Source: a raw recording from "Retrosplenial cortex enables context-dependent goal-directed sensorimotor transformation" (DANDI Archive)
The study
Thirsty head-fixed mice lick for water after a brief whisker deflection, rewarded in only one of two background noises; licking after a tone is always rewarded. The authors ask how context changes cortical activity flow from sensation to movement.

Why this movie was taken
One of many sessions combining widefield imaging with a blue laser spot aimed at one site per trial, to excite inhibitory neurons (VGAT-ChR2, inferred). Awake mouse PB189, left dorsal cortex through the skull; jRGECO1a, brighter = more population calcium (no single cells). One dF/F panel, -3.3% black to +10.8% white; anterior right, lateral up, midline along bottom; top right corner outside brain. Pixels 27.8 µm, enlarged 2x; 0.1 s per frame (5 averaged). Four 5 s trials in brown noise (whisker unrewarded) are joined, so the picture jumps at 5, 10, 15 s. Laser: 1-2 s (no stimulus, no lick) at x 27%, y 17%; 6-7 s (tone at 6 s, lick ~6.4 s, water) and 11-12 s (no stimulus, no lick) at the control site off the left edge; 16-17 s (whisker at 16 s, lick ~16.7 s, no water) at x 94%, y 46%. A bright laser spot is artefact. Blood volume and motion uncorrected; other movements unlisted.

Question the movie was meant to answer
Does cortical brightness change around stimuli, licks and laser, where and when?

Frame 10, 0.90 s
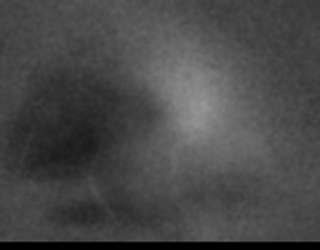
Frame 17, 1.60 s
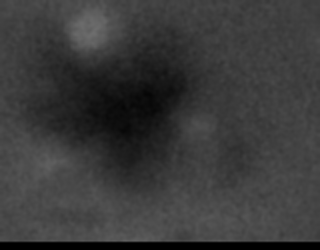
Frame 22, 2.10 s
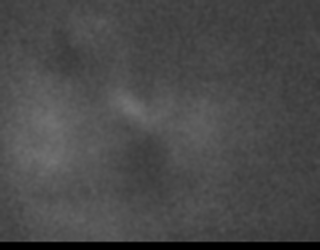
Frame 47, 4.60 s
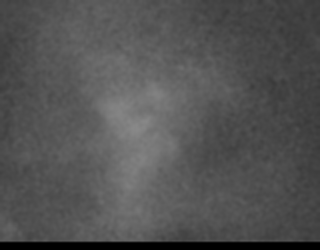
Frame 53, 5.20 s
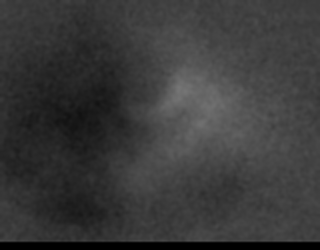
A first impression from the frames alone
Twin visual and retrosplenial troughs recur as one motif in several trials. Seen: a rounded posterior trough and a separate strip along the midline are low together at 0.9, 5.2, 6.0, 7.9 and 18.7 s, in three of the four trials, before stimuli and after licks. They can separate: at 19.3 s the visual trough is deep while the midline strip has recovered. Known: retrosplenial and visual areas are strongly interconnected, and cortical state varies with arousal. Inference: this may be a discrete network 'off' mode with shared thalamic or neuromodulatory control, rather than a general anterior-posterior seesaw. The notes describe single dips but do not treat the paired geometry as a repeating unit. It could mark disengagement or a movement state.

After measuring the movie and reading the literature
Visual and midline cortex sometimes dim together
In awake mice, about a third of brief dimmings of visual cortex came with a dimming near the midline, more than chance in most recordings, but another neighbouring area joined almost as often, so the paired dark patches look like one form of loosely shared posterior fluctuation rather than a fixed 'off' unit.

The tests that would decide this most directly, haemodynamic correction, pupil and face tracking, and whole-session statistics, cannot be run on these files. What can be measured leans against a paired 'off' unit.

The pictures are real. At all five named times a visual patch and a midline strip, retrosplenial by the approximate atlas, are low together, far beyond the 0.03% noise. Two of the five pairs (0.9 and 7.9 s) are cleanly separated; in the other three the cortex between falls nearly as far. Either patch also dips alone, including at 19.3 s as the reader said and at 18.5 s in reverse.

Similar frames appear in four of four other calcium movies, from the same mouse and two others, one without a laser. But across all five calcium movies only 28 of 91 visual troughs carry a separate midline dip.

Is that more than chance, and is it special? With a within-trial shift null and the rest of cortex regressed out, 33 of 105 visual dips coincide with midline dips against 13.3 expected. The excess is significant in three of five movies and not in two. A lateral site at the same distance gives 28 of 103 against 12.0, so the partner is not exclusive. Whisker and motor cortex fall below chance, which makes the sharing mainly posterior. Trough factorisation finds no joint visual-midline component in five of five movies. In the main clip's raw low-visual frames, whisker cortex joins as often as the strip.

Blood and motion contribute an unknown share. In the one tdTomato mouse, visual and midline dips also coincide (7 of 20 against 2.1 after regression), though nearly everything there coincides, the changes are small, and no discrete pairs pass the 0.3% threshold. An SD-scaled threshold flags 34 tdTomato frames, so that control limits amplitude rather than relative shape.

Processing is unlikely to create separate patches, since smoothing is under a pixel and filtering respected the trial joins. Averaging to 10 Hz does blur fast rhythms. Some dips alternate every 0.2 s or so, as the known 5 Hz bouts shared by visual and retrosplenial cortex would (PMC12894671), but this sampling cannot decide. Post-ripple deactivation is another published candidate (PMC9876570).

Seen: intermittent joint dimming in five short calcium excerpts from three mice. Untested: cause, area identity, arousal, disengagement. The passages read in the source paper analyse baseline correlations, including from retrosplenial cortex, but not these troughs. What remains new is small: an uncorrected calcium example, during a lick task, of known visual-retrosplenial coupling.

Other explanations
(1) Discrete visual-retrosplenial 'off' mode with shared control (about 5%): for, above-chance coincidence and similar pictures in three mice; against, no joint NMF component in 5 of 5 movies, lateral cortex coincides nearly as often, 63 of 91 V troughs lack a separate midline dip.
(2) Wholly global fluctuation plus light scatter (about 8% as complete account; a contributor): for, gap r=0.96 with RS, and in main S1 shares low-V frames as often as RS does (26 vs 24 of 40); against, clear strip at f10 and f80, in other4 f34 and f75, and S1 and M2 coincidence falling below chance after global regression while RS stays above.
(3) Blood volume or motion (about 7% as main cause; a contributor): for, tdTomato V and RS coincide (14 of 27 vs 2.5; after regression 7 of 20 vs 2.1); against, small tdTomato changes at V troughs (-0.2% vs -1.0 to -1.6%), smooth rise toward midline vessels, non-specific coincidence with nearly every site, 0 discrete pairs at 0.3%. At an SD-scaled threshold the detector flags 34 tdTomato frames, so the absence holds for size, not for relative shape.
(4) Laser: rejected as general cause; pairs occur before or after it and in the laser-free movie other4.
(5) Post-ripple deactivation, strongest in retrosplenial cortex (PMC9876570): compatible, untestable here.

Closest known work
Nearest: PMC12894671 (opened): awake widefield voltage imaging with haemodynamic correction; about 5 Hz bouts, spontaneous and visually evoked, in V1 and retrosplenial cortex but not barrel or motor cortex, mean lag about 18 ms, evoked cycles with population hyperpolarisation. Same: the two areas, awake, sub-second co-occurrence. Differs: voltage, rhythm rather than single troughs, no lick task. Left as new: only that similar paired dips are visible in uncorrected jRGECO1a frames during a lick task.
PMC9876570 (opened): awake hippocampal ripples accompanied by neocortical voltage deactivation, strongest in retrosplenial cortex, V1 plotted. Differs: ripple-triggered average, voltage.
PMC7142160 (opened): posteromedial and retrosplenial areas suppressed early in texture trials, calcium. Differs: trial averages across learning.
PMC11116703 (opened): ICA of widefield calcium separates visual and retrosplenial components, as our NMF does; retrosplenial co-activation dominates under anaesthesia.
PMC7181800, PMC7096182 (abstracts only): hippocampal-retrosplenial ripple coupling.

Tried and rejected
My first coincidence test (11, 14, 11, 10, 6 same-frame dips vs 3.2, 4.5, 4.3, 4.8, 2.8) lacked comparison sites and global regression; a check shows much of it is not specific to RS. With its looser +/-1 frame window, other2 (17, 95th percentile 17) and other3 (11, 11) only reached the null limit.
Gap-regressed V-RS correlation is negative in all six movies (-0.34 to -0.89, strongest in tdTomato): judged scatter or gradient mixing, not evidence either way.
RS-to-ridge contrast is not deeper at V troughs than at shifted times (p 0.52-0.995), and a local RS dip is less likely when V has a local dip (0.17-0.52 vs 0.56-0.78). Both go against a pair but are biased by scatter and by the shared ridge.
RS leading V: one event (f186 to f188); cross-correlation peaks at zero lag in all six movies.
0.2 s alternation: longest run 4, 4, 3, 2, 4 in the calcium movies vs null mean 1.7-2.2; suggestive only.
Processing: 25th-percentile baseline shifts levels but not same-frame contrasts within a trial; 5-frame averaging blurs and may alias rhythms near 5 Hz; 0.8 px smoothing is too small to make patches; trial joins handled by filtering within trials. Black clipping reaches 31% of pixels at f114 and 8% at f116 and under 3.5% at f60-61, so those depths are underestimates. The clips are short excerpts (four 5 s trials, or 30 s for other4), so rates are not session estimates.

